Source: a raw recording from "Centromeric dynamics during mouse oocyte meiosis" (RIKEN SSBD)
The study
Confocal time-lapses of mouse oocytes in meiosis, on SUMO, PIAS ligases, Sgo2 and PP2A at centromeres, and on centromeric cohesion.

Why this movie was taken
It is one of several recordings of oocytes expressing mNeonGreen-CENP-C, some Sgo2-/- and some Sgo2+/+; this oocyte is Sgo2-/-. Nobody chose it for what it shows, so it may be uneventful. Left panel: fluorescence, a maximum projection of 21 planes 1.2 µm apart, so objects at different depths overlap. Green is mNeonGreen-CENP-C (CENP-C targets kinetochores); magenta is not named for this set and is probably H2B-mCherry (chromosomes). Right panel: transmitted light, middle plane only. The field is 30 µm (0.068 µm per pixel), so only part of the oocyte may be in view. 398 frames, about 1.81 min apart, from 0 to 716.7 min; no clock is printed and the meiotic stage at the first frame is not recorded. Whole-field jumps are probably the microscope re-centring on the chromosomes. Images are smoothed, gamma 0.8, with one fixed contrast per channel for this movie alone; bleaching is uncorrected, so brightness should be compared with care.

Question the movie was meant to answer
The record states none; presumably, how do the chromosomes and the CENP-C signal behave over time in a meiotic oocyte without Sgo2?

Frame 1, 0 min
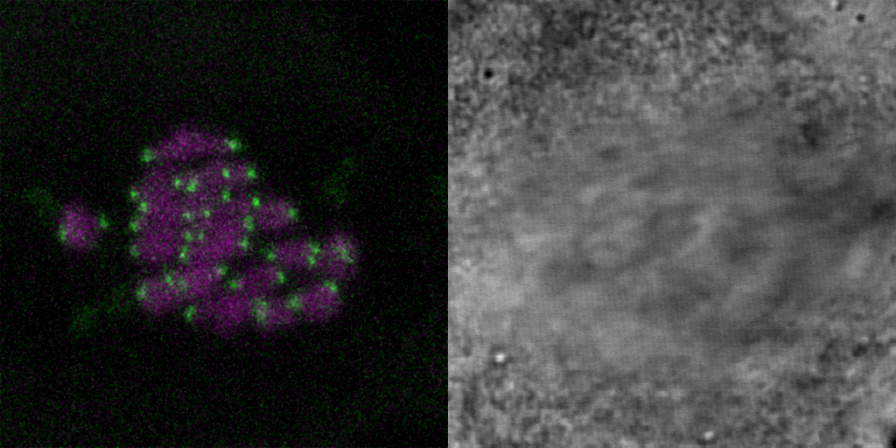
The oocyte is probably in prometaphase I, with its bivalents pulled toward opposite spindle poles but not yet gathered into one plate. A mouse oocyte normally carries 20 bivalents, each a pair of homologues joined by chiasmata and by cohesion along the arms. The two sister kinetochores of each homologue act as one unit, so a bivalent under tension shows CENP-C at its two ends. The uppermost bivalent here does exactly that, and several others lie roughly parallel to it, which suggests the spindle axis runs along their length. The granule-poor cytoplasm around them in transmitted light fits a spindle that excludes organelles. One chromosome sits apart, probably near a pole, with CENP-C on opposite sides, so it may be a bivalent that has not congressed. Faint CENP-C-channel patches away from the chromosomes could be pole-associated material or autofluorescence; I cannot tell.

From other work, separase cleaves arm cohesin at anaphase I, while Sgo2 brings PP2A to centromeres to shield the Rec8 there, keeping sisters paired until meiosis II. Sgo2 also influences kinetochore–microtubule attachment. Without it, homologues should still separate, but sisters would be expected to lose their hold on each other afterwards. The test is whether paired CENP-C foci come apart after anaphase I.

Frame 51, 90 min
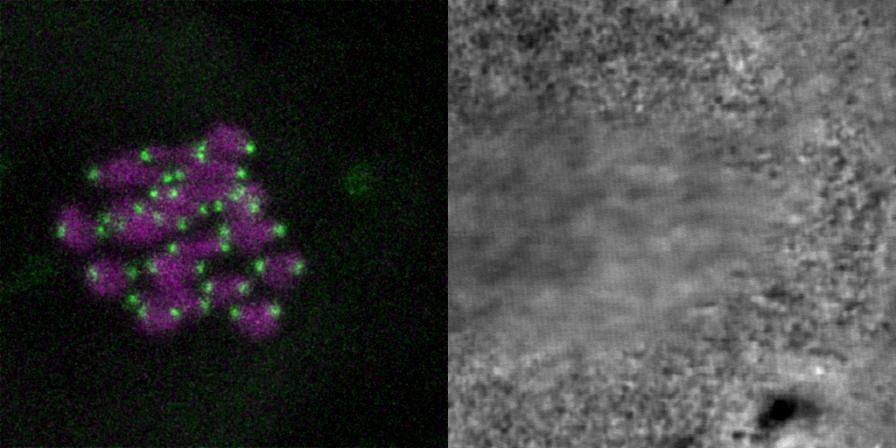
The oocyte is still in prometaphase I: its bivalents keep changing position along the spindle, and the stragglers are being drawn back toward the middle without yet forming a plate. The bivalent that sat alone near one pole stayed apart for about an hour and now lies against the main group. Others wandered toward the opposite pole, and one was still isolated at 60 min before it too came closer. The set spans roughly 16 µm along the axis, down from about 20 µm at the start and more at 31 min. Kinetochore microtubules growing and shrinking, with chromokinesin pushes on the arms, probably drive this.

Clearly resolved bivalents, including the outliers, keep CENP-C at opposite ends, so homologues are still joined; this strengthens the bivalent reading of the original outlier. No anaphase has occurred, so Sgo2's role in protecting sisters is untested. The faint patches recur beyond both ends of the set, favouring pole-associated material. Without a control, I cannot attribute the slow alignment to Sgo2 loss.

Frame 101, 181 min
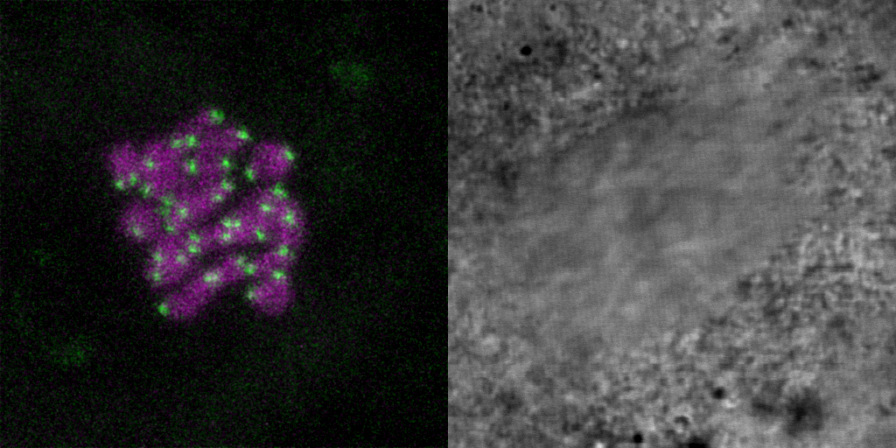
The bivalents are still congressing: no anaphase has begun, but the set now spans about 14 µm along the spindle axis, down from 15–16 µm, and is slightly wider across it, so it is moving toward a plate, though still a loose one. Progress is uneven. One bivalent at the group's poleward edge left it almost at once and stood clear from about 92 to 105 min with CENP-C on opposite sides. It had rejoined by about 115 min, and probably the same one moved poleward again around 135 min and was back by 150 min, suggesting its attachments were still being adjusted.

The spindle axis turned gradually by about 25–30°. The faint pole patches, the long bivalents and the granule-poor zone all tilted together, which strengthens the pole reading; the patches sometimes appear as several spots, as expected of acentriolar poles. A rolling oocyte could look the same. The outermost patches also moved apart, from about 22 to 26–27 µm, so the spindle either lengthened or came to lie flatter in the imaged plane.

Homologues in the clearly resolved bivalents remain joined without Sgo2, consistent with intact arm cohesion; centromere protection remains untested.

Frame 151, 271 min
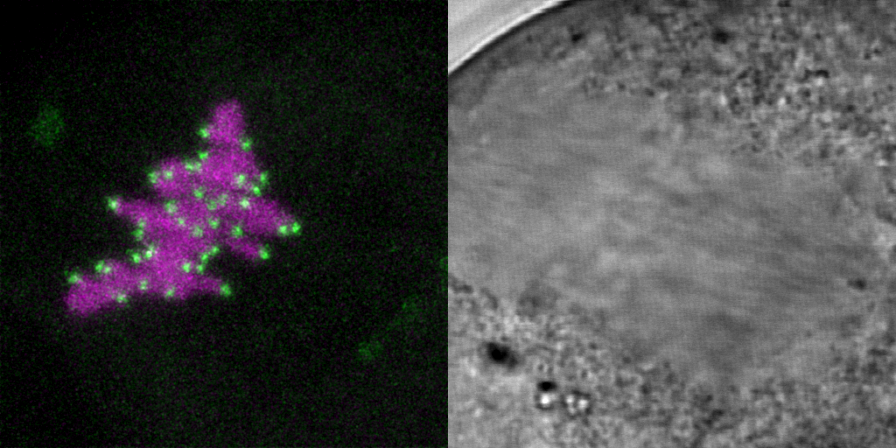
The bivalents line up in a compact plate, and some are then pulled partly out of it without homologues separating. They still spanned about 13 µm along the spindle at 226 min, but by 256 min they had gathered into a plate roughly 6–7 µm thick, with CENP-C lining both faces: homologous kinetochores pulled toward opposite poles. Part of this tightening is probably the view. The pole patches moved from about 26 to nearly 30 µm apart and spindle fibres became visible along the clear zone, so the spindle was turning flat into the imaged plane and its plate edge-on. Either way, Sgo2 loss did not prevent alignment.

From about 265 min several chromosomes stretch out of both faces, CENP-C leading and arms trailing, and at 271 min the set spans about 12 µm. Bivalents under uneven pulling, or a plate beginning to tilt, fit better than anaphase I: the mass is still continuous, and the pole patches draw in to 26–27 µm. In another Sgo2-/- oocyte from the same session, anaphase I split the plate into two sets about 14 µm apart within roughly 7 min. Close paired foci at some leading tips may be sisters still together, though projection makes this uncertain.

The axis turned about 100°. The nearest cortex shifted the same way, so oocyte rolling probably contributed. One pole now lies near the cortex.

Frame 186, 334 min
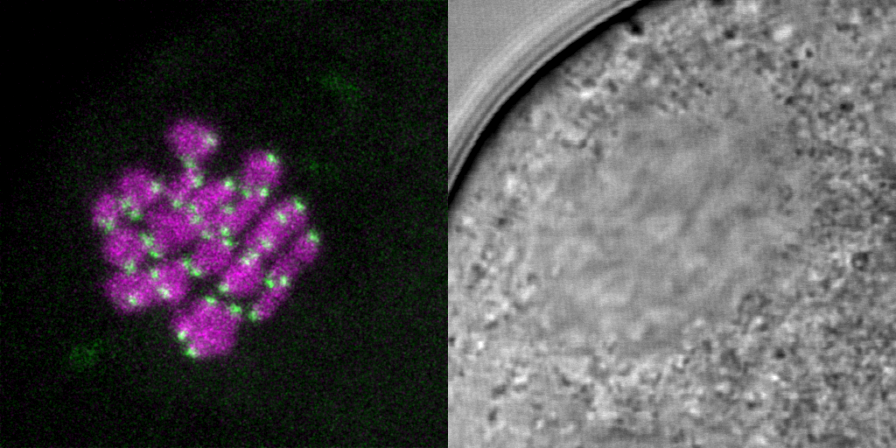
The oocyte stays in meiosis I: its bivalents remain one group, and neither two sets nor a polar body has formed. The continuous mass opens into many distinct bodies, mostly between 271 and 303 min, then holds its layout. The uppermost bivalent, clear of the others at 287 min, has CENP-C on two sides. The long parallel bars also carry CENP-C at both ends, but they are about 7 µm long with more foci midway, so each is probably two bivalents in line rather than one stretched bivalent. Close CENP-C pairs at some ends are probably sister kinetochores still side by side, but protection through anaphase remains untested.

The group now spans about 14–15 µm both along and across the axis. A tilted view of the plate probably explains much of this. While the group opened, the pole patches drew in to about 24 µm before settling near 25 µm, the spindle fibres faded, and the clear zone along the axis shrank to roughly 18 µm, shorter than the distance between the poles. The spindle therefore seems to cross the imaged plane obliquely. Some real loosening remains possible.

The spindle axis turned about 75–80° while the visible cortex turned far less, suggesting the spindle rotated within the oocyte. It now lies roughly parallel to the nearest cortex, no longer aimed at it.

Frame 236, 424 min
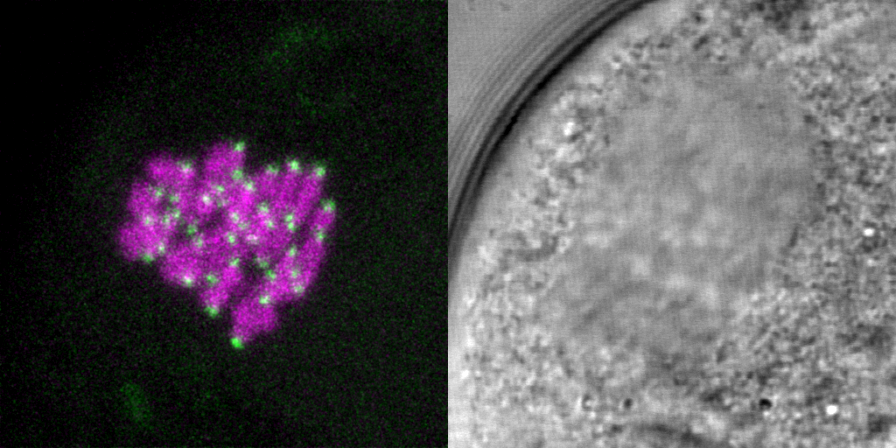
The oocyte is still holding in meiosis I: its bivalents are being repositioned on an established spindle, and anaphase has not begun. They loosen and then pack together again. A gap opens within the group around 379 min, when the set spans about 15 µm along the axis, and closes by 394–410 min, leaving about 13 µm at 424 min. One bivalent protrudes toward the lower pole from about 390 min, CENP-C leading, probably because pull on that side is stronger.

The pole patches move slightly apart, from about 25 to 27–28 µm, while spindle and bivalents turn together by roughly 25°. The clear zone along the axis is still only about 20 µm and shows no clear fibres, so the spindle is probably still tilted and the true thickness of the plate cannot be read. The gap and the protruding bivalent change within minutes while the poles barely move, so these are real rearrangements rather than effects of the view.

Around 399 min the protruding bivalent clears the group and shows CENP-C at its tip and near its inner end, about 4 µm away, so its homologues probably remain joined. In other work, anaphase I comes many hours after nuclear-envelope breakdown, so this wait alone does not show a Sgo2 defect.

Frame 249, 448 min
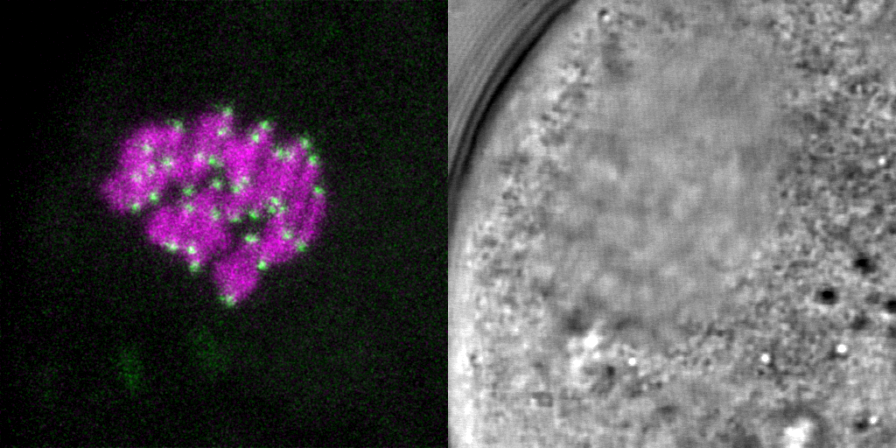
The oocyte remains in metaphase-like meiosis I, with bivalents still shifting and no clear anaphase onset. By 444–448 min a cleft opens through the set, leaving chromosomes on its two sides. It resembles the gap that opened and closed earlier, and homologue separation is a poor explanation: CENP-C foci also line the cleft, whereas separating homologues should have CENP-C leading poleward and arms trailing inward. Chromosomes at one edge still bridge the two sides. The bivalents are more likely loosely stacked, or spread in view by a tilted plate, with their homologues still joined.

The protruding bivalent moves in briefly at 428 min, out again until 444 min, then partly back, probably as pulling from the two poles shifts. It keeps CENP-C at its pole-facing tip and near its inner end. Two foci there could be parted sisters, but one may belong to a neighbour.

The lower pole repeatedly shows two patches about 4–5 µm apart, as it had near 410 min, fitting a broad acentriolar pole. Spindle and bivalents turn by only a few degrees. The main patches lie about 26–29 µm apart, with no steady lengthening of the kind anaphase would bring.

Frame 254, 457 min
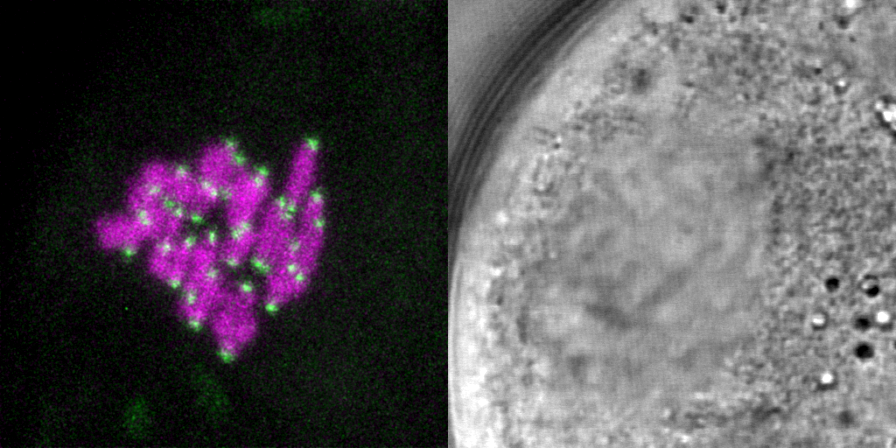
The bivalents are loosening further along the spindle, with individual ones pulled toward opposite poles, but homologues have not separated as two sets. The clearest is an edge bivalent that slides toward the upper pole from 450 min, CENP-C leading, and stands out as a thin bar by 455 min, then pauses. CENP-C foci near its inner end, about 5 µm from the tip, fit a stretched bivalent with homologues still joined, though they may belong to neighbours. The lower bivalent stays out and a neighbour now extends beside it. The set spans about 15–16 µm along the axis, up from 13–14 µm.

Kinetochore pulling probably drives this. It could be the first step of anaphase I, but CENP-C foci still line the central gaps and chromosomes still run across them. The outermost pole patches stay about 28–29 µm apart, so the change is not a change of view, and the spindle shows no clear elongation. In another Sgo2-/- oocyte from the same session, anaphase I parted the plate into two sets within about 7 min. No sister CENP-C pair has clearly parted.

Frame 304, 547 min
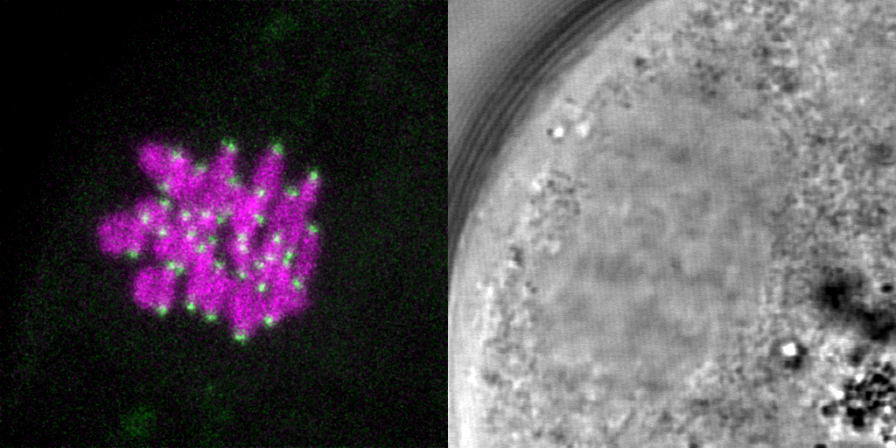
The oocyte remains in a metaphase-like meiosis I, and the loosening at 457 min was not the start of anaphase. The central gaps close within about 15–30 min, and the set shortens from 15–16 µm to about 13–14 µm along the spindle axis. The lower bivalent has drawn back toward the group and the long edge bivalent no longer stands out, probably because opposing kinetochore pulls keep being adjusted. Another bivalent nearly leaves the group at 516 min, with CENP-C on two sides, and has rejoined it by 533 min.

No bivalent has left for a pole, so homologues appear to stay joined. The longest bars carry foci along their length and may be several bivalents in line. The pole patches remain about 28–29 µm apart and the axis barely turns.

In other work, oocytes lacking Sgo2 show delayed bi-orientation, more stretched bivalents without a longer spindle, and weaker checkpoint silencing (PMC3816256). The restless plate is compatible with that, but without a control or known starting time I cannot call it a delay. Sister protection remains untested.

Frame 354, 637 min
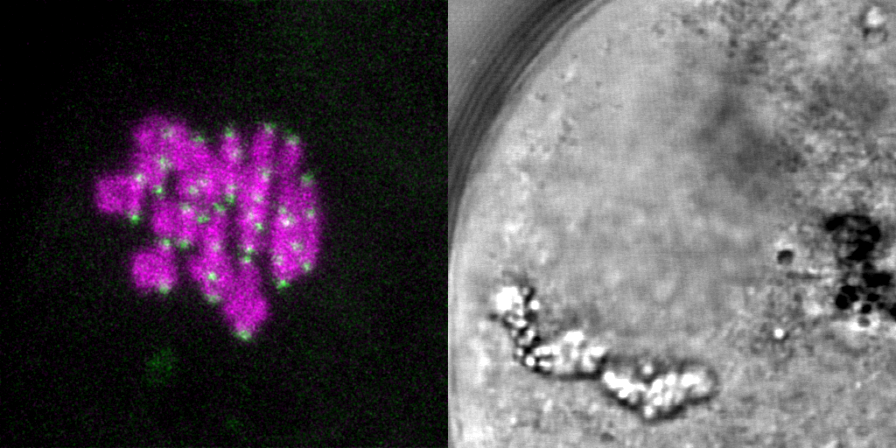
The oocyte is still in a metaphase-like meiosis I, and its bivalents are still being pulled about without separating. One, probably the same each time, is drawn far toward the upper pole at 578 min, back by 592, out again at 607 and back by 623. It keeps CENP-C at its leading tip and about 5 µm inward, so its homologues remain joined and its attachments are probably being rebalanced. The lower bivalent protrudes again at 637 min.

The brighter lower pole patch moves gradually from about 13 to 10 µm from the group's centre, while a fainter neighbour stays farther out. The pole may therefore be reorganising rather than the spindle shortening; there is no anaphase elongation.

A clump of refractile granules, perhaps lipid droplets or vesicles, gathers beside that pole from about 607 min, though it may be drifting into the imaged plane.

After over ten hours, delay or arrest is more plausible, but Sgo2 loss and imaging stress cannot be distinguished. Some CENP-C foci lie in close pairs; sister protection remains untested.

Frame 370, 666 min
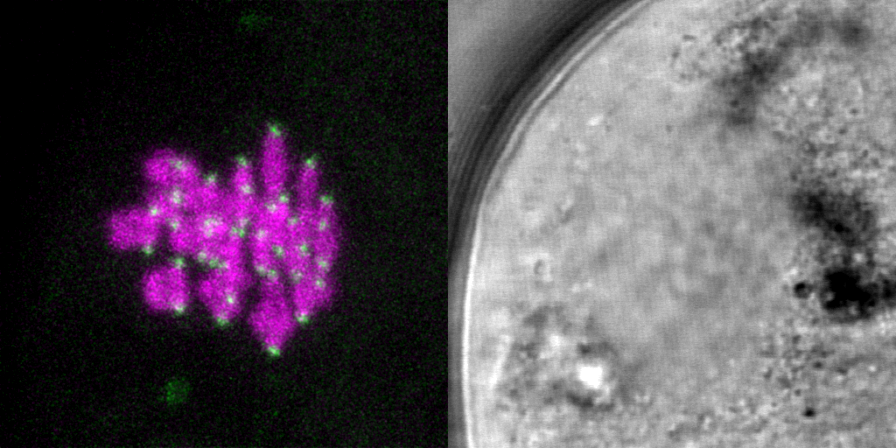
The bivalents are still under bipolar tension in metaphase-like meiosis I, with individual ones pulled out while the rest hold their layout. The lower bivalent stays displaced toward its pole, and at 657–661 min its inner end clears the group, showing CENP-C at both ends about 5 µm apart. That supports a whole bivalent with its homologues joined, not a chromosome that has segregated. A bivalent on the opposite side edges poleward, drops back around 652 min and stands out again by 666 min, CENP-C leading, with more CENP-C about 4–5 µm inward.

The set spans about 15–16 µm, as loose as at 457 min, when the loosening reversed. The pole patches remain about 25 µm apart, so there is no anaphase elongation. The refractile clump fades almost as it appeared, which favours drift through the imaged plane over recruitment to the pole.

Unbalanced kinetochore pulls probably sustain this, but Sgo2 loss remains unproven as the cause, and sister protection is still untested.

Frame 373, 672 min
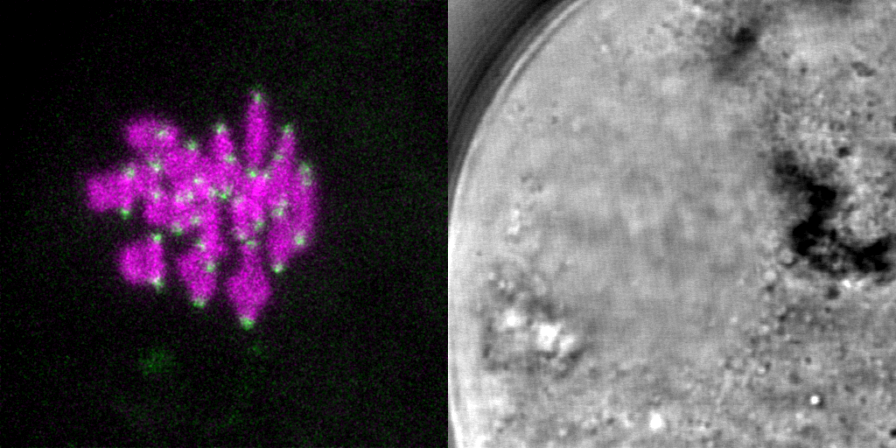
The bivalents stay under bipolar tension with no anaphase onset: over these six minutes they hold their layout, the set still spanning about 15 µm. Both protruding bivalents remain extended, each with CENP-C at its outer tip and again about 5 µm inward, so the pulling is sustained but has not parted homologues. The pole patches are still about 25–26 µm apart at 670 min, before one leaves the field.

Bivalent shape may show where the homologues are linked. Two on the side nearer the cortex carry CENP-C foci only about 3 µm apart, with arms bulging away from the spindle, as expected of telocentric mouse chromosomes joined by a chiasma near the centromeres. The two protruding bivalents, with foci about 5 µm apart, may have more distal chiasmata. The longest bars on the far side carry further foci along their length and are probably two or more bivalents in line. The differing stretch need not, therefore, reflect Sgo2 loss, although Sgo2-deficient oocytes in other work do show more stretched bivalents and chiasmata shifted toward chromosome ends (PMC3816256).

One faint patch lies roughly 2 µm beyond the lower bivalent's tip, compatible with a pole fragment drawing it out. Sister protection remains untested.

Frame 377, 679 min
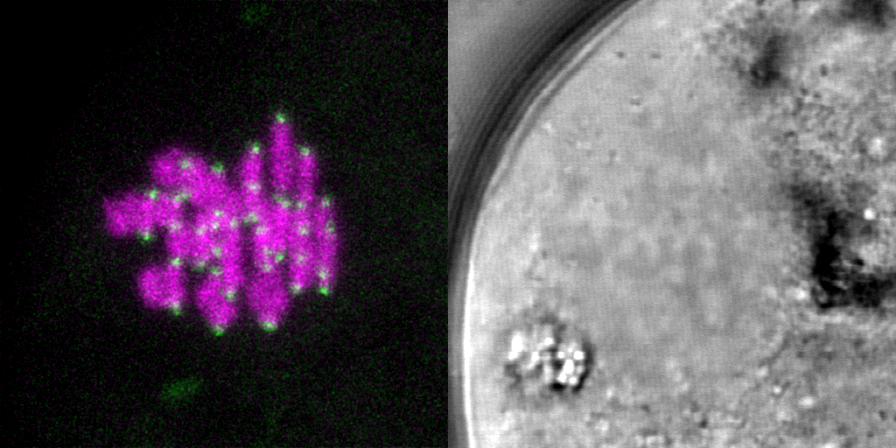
The bivalents are still in a metaphase-like meiosis I, and the two protruding ones are pulled back, showing that their displacement was again reversible. The lower bivalent retreats steadily until its tip is level with its neighbour's. The upper one withdraws until 677 min, shortening the set from about 15.5 to 13 µm, then moves out again by roughly 1.5 µm within two minutes. Its outer and probable inner CENP-C foci stay about 5 µm apart throughout, so it probably slides as a linked pair of homologues rather than stretching. That fits kinetochore microtubules shortening on one side while lengthening on the other.

The pole patches remain about 26 µm apart, so there is no anaphase elongation.

On the bivalent farthest from the cortex, CENP-C resolves into two foci about 1 µm apart at the lower end from 675 min, with a wider pair near the upper end. Sister kinetochores could be parting, but two overlapping bivalents would look the same. Sister protection after anaphase remains untested.

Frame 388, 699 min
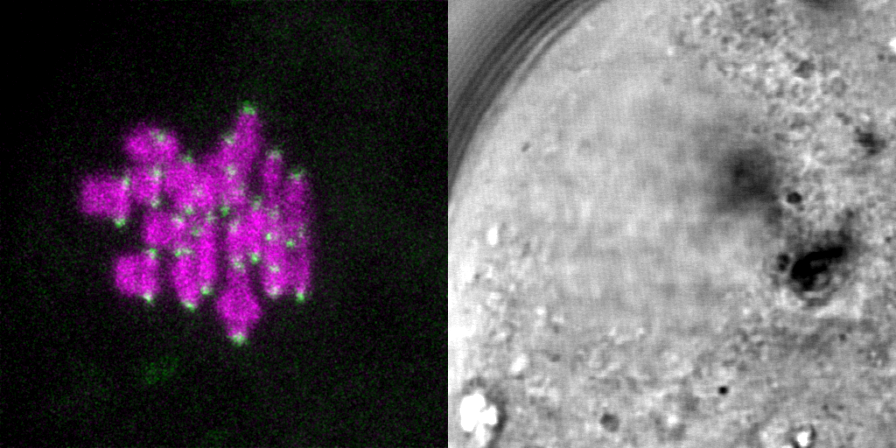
The bivalents remain under tension in metaphase-like meiosis I, with edge bivalents moving back and forth and no anaphase onset. The upper one moves out until 682–686 min and then partly withdraws. While it is out, its inner end clears the crowd and shows CENP-C about 5 µm from the outer focus, strengthening the earlier inference that it is a whole bivalent with its homologues joined. The lower one edges poleward, slips back around 695 min, then advances about 1.4 µm by 699 min. Its foci stay about 5 µm apart and its arms bulge between them, so the linked pair probably slides as kinetochore microtubules lengthen on one side and shorten on the other.

The set ends near 15.5 µm. The pole patches stay about 25–26 µm apart while both are visible, and the spindle comes no closer to the cortex.

The two lower foci on the bivalent farthest from the cortex are not consistently resolved later, which favours overlap over parted sisters. Sister protection remains untested.

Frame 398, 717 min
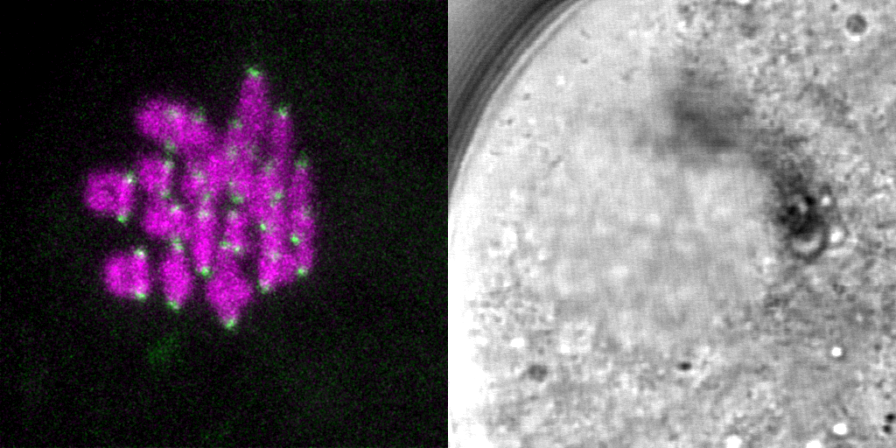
The oocyte ends the recording still in metaphase-like meiosis I, its bivalents under bipolar tension and more strung out along the spindle. The set shortens slightly to about 14.7 µm at 704 min, then lengthens to nearly 17 µm by 711–713 min and holds there, mainly because the upper bivalent slides poleward. At 711–713 min both protruding bivalents show CENP-C at the outer tip and again about 5 µm inward. The compact ones nearer the cortex keep foci under 3 µm apart. Homologues therefore remain linked, and this is unlikely to be anaphase, though the movie stops before a reversal could confirm it.

The lower pole patch stays about 11 µm from the group's centre, and no polar body forms at the visible cortex.

Over almost 12 hours, chromosome linkage and kinetochore CENP-C persisted without Sgo2. Delay or arrest is plausible, perhaps from continued checkpoint signalling or imaging stress. Because homologues never segregated, this oocyte cannot show whether sisters lose centromeric cohesion after anaphase I.

